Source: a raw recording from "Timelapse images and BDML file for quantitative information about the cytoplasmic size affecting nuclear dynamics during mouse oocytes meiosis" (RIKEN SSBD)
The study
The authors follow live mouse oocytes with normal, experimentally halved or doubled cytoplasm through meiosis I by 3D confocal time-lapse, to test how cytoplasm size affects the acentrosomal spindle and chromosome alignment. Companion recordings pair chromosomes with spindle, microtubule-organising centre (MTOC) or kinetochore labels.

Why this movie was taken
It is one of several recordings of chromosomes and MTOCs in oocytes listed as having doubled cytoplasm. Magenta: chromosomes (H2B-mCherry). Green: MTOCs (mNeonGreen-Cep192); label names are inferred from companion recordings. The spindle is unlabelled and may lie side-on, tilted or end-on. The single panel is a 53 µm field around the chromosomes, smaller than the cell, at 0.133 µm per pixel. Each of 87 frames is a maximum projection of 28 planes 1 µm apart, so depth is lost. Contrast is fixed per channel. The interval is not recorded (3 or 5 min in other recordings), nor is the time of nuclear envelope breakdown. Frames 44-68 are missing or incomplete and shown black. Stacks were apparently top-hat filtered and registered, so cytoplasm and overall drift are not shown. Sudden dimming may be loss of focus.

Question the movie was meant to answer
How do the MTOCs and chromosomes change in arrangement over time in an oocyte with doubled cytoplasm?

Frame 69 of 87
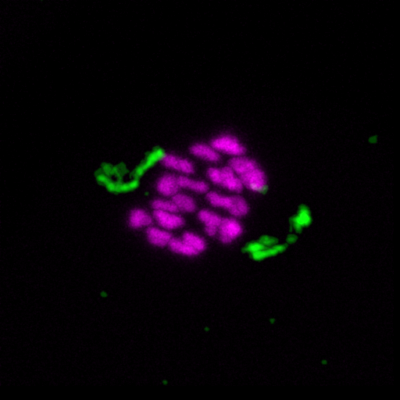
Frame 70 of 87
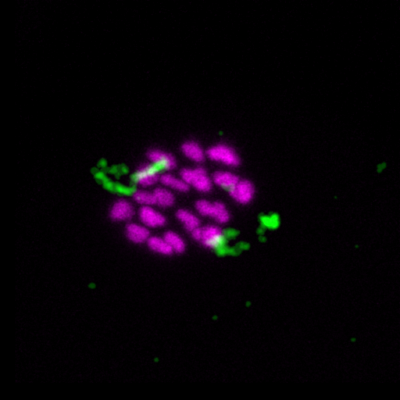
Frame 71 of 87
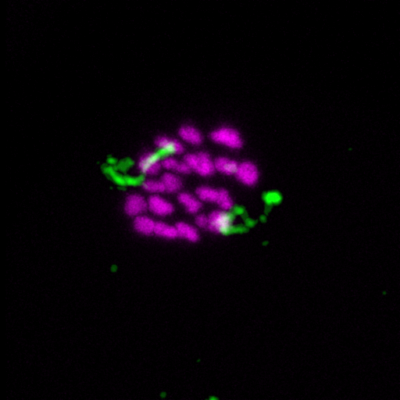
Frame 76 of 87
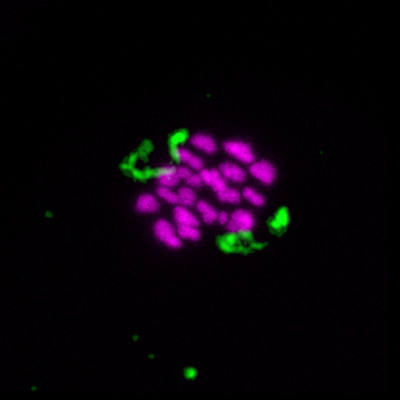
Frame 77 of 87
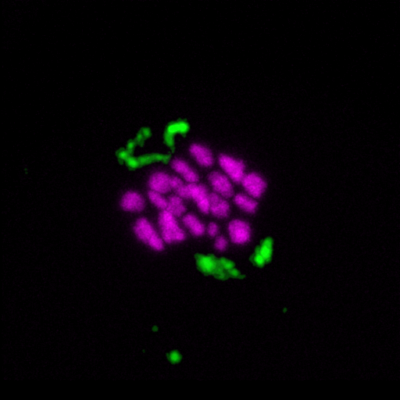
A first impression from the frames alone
Bivalent shape argues that the several-row belt at frames 69-72 is real misalignment, not only a tilted plate. Seen: at frames 69-72 many bivalents are clearly longer than wide, with their long axes close to the pole axis, yet they lie three to four deep along that axis, in a belt about 15 µm deep between poles only about 20-22 µm apart. Inference: a bioriented bivalent is elongated along the spindle axis, so strong tilt should foreshorten it toward a round outline. The elongated outlines therefore suggest the spindle is fairly close to the image plane here, and that the rows include truly unaligned bivalents. By frames 79-84 many bivalents look rounder and the poles closer together, as tilt predicts, but the belt gets narrower along the axis (about 12 µm), whereas tilting a thin plate should widen it. Late congression partly hidden by growing tilt would fit both. This qualifies my earlier view that tilt probably hides a plate. Known: published work on mouse oocyte cytoplasm size reports poorer alignment with large cytoplasm, so the defect would not be new; the use of bivalent shape as an internal tilt gauge is the useful part.

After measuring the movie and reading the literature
Rocking spindle makes the chromosome belt look deeper
In this mouse egg cell the chromosome pairs seem stacked several deep between the spindle poles, but the stack mostly deepens when the poles appear closer, as a rocking, tilted spindle would give, so this flat picture cannot show whether chromosomes are also truly out of place.

The test that would decide this, a 3D measurement of the spindle axis and of each bivalent's distance from the equator, cannot be run: the movie is a maximum projection. This is one cell, and it was never seen edge-on.

Before anaphase I, paired homologues (bivalents) form a plate across the spindle. In frames 69-72 they look stacked three to four deep between two MTOC poles. The first reader argued that, because bivalents look elongated along the pole axis, the spindle must lie near the image plane and the stacking is real misalignment. The picture is there: the belt is 12.5-14.8 µm deep and bivalents are about 1.6 times longer than wide. The poles, however, are 15.7-16.8 µm apart in frames 70-71, not 20-22, and are on average no closer in 79-84.

Projection could have produced much of this. From frame 69 to 76 the belt deepens as the projected poles approach and thins as they part in 6 of 7 intervals (r=-0.93), also when belt thickness is measured from chromosomes alone (r=-0.96); over all 16 intervals it is 10 (r=-0.65). MTOC material covers outer rows in the short frames only. Three doubled siblings show the same coupling, and L10 turns from narrow plate to several-row belt and back. Changing tilt is the natural reading.

Bivalent outline is an unreliable tilt gauge: its ratio rises with pole distance in 2 of 5 movies, not clearly in this one, and elongated bodies stay elongated at 45 degrees.

Much counts against a simple thin plate. Frame 69 has the longest pole distance and still a deep belt. Bivalents here are more elongated than in siblings and control at matched pole distance (1.60 against 1.16-1.28). One doubled sibling, L1, never shows a narrow plate in 9 long-distance frames; 3 of 4 other movies do. The rocking window was chosen after inspection, level correlations are weak or absent, belt width also followed pole distance in that window, and after frame 76 the coupling is unclear. The late narrowing is not explained by fixed-length tilt, as the reader noted, but the control shows a similar shortfall.

I hold thin plate plus tilt at about 55%, tilt plus some real spread at 33%, mainly real misalignment at 12%. The cause of any spread, including cytoplasm size, is untested.

A review credits Kyogoku and Kitajima 2017, which I could not open, with the effect of oocyte volume on congression. The nearest paper opened, PMC7125192, measures plate width only on spindles parallel to the imaging plane. What remains is a caution, not a new biological finding.

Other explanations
1. Mixed: tilt plus a genuinely thicker late-prometaphase plate that tightens by frame 85 (about 33%). For: frames 69-70, the strong elongation, L1's persistent depth, later narrowing, reported congression effects of large cytoplasm. Against: the control also falls below fixed-length tilt expectation in frames 15-16 (3.40, 3.26 against about 4.0, inferred), so the narrowing is not specific to doubled cytoplasm.
2. Spindle near the image plane, belt mostly real misalignment, as the first reader argued (about 12%). For: elongated outlines; frame 69. Against: rocking and toggling overlap; needs a spindle near 21-22 µm when siblings reach 25-31 µm.
3. Bivalent outline as a tilt gauge: unreliable rather than useless. Ratio should rise with D. It does in 2 of 5 movies (L1 rho 0.66, p=0.004; L3 0.50, p=0.03), and not clearly in L12 (-0.23), L10 (-0.18) or the control (0.31, 8 frames). Axial length rises weakly with D in L10 (0.34, p=0.016) and L3 (0.45, p=0.046), not in L12 (-0.06). In L12 deeper belts have more elongated bivalents (rho +0.72), opposite to tilt. Geometry: a true ratio of 2.2 still projects as 1.71 at 45 degrees.
4. Segmentation, duplicate frames, saturation: unlikely.

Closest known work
Nearest opened: PMC7125192 (passages): mouse meiosis I plate width by bounding box, measured only on spindles parallel to the imaging plane (controls 11.23, treated 13.37 µm). Same readout and it already avoids tilt by selection; differs in cause (cortical tension). Nothing biological is left as new here, only a caution about reading these projections.
PMC10889803 (passages): review; oocyte volume changes congression and spindle morphology. No shape gauge in passages read.
PMC6680117 (passages): 3D centromere tracking with equator distance and chromosome-axis angle, meiosis II; the right measurement.
PMC5797964 (passages): meiosis I misalignment after HSET overexpression; different cause.
PMC7253481 (passages): same laboratory, 3D spindle reconstruction in meiosis I; different question.

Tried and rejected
- Brightness gradient along the pole axis as depth cue: r 0.38-0.73 in 69-76, near 0 later, but control edge-on frames reach -0.58; not relied on.
- MTOC pole shape as ring-tilt gauge: clusters too irregular.
- Pole search radius of 95 pixels clips the poles and inflates the slope; thickness uses 120 pixels, sign unchanged.
- Belt width as a negative control: no link to D in L10 (r 0.00) or L1 (0.00), weak in L3 (0.26) and control (0.48), but r=0.77 in L12 69-76, which counts against a clean reading.
- My first draft said bivalent shape fails as a gauge; a check narrowed this to unreliable, because it works in L1 and L3.
- 3D measurement: not possible.

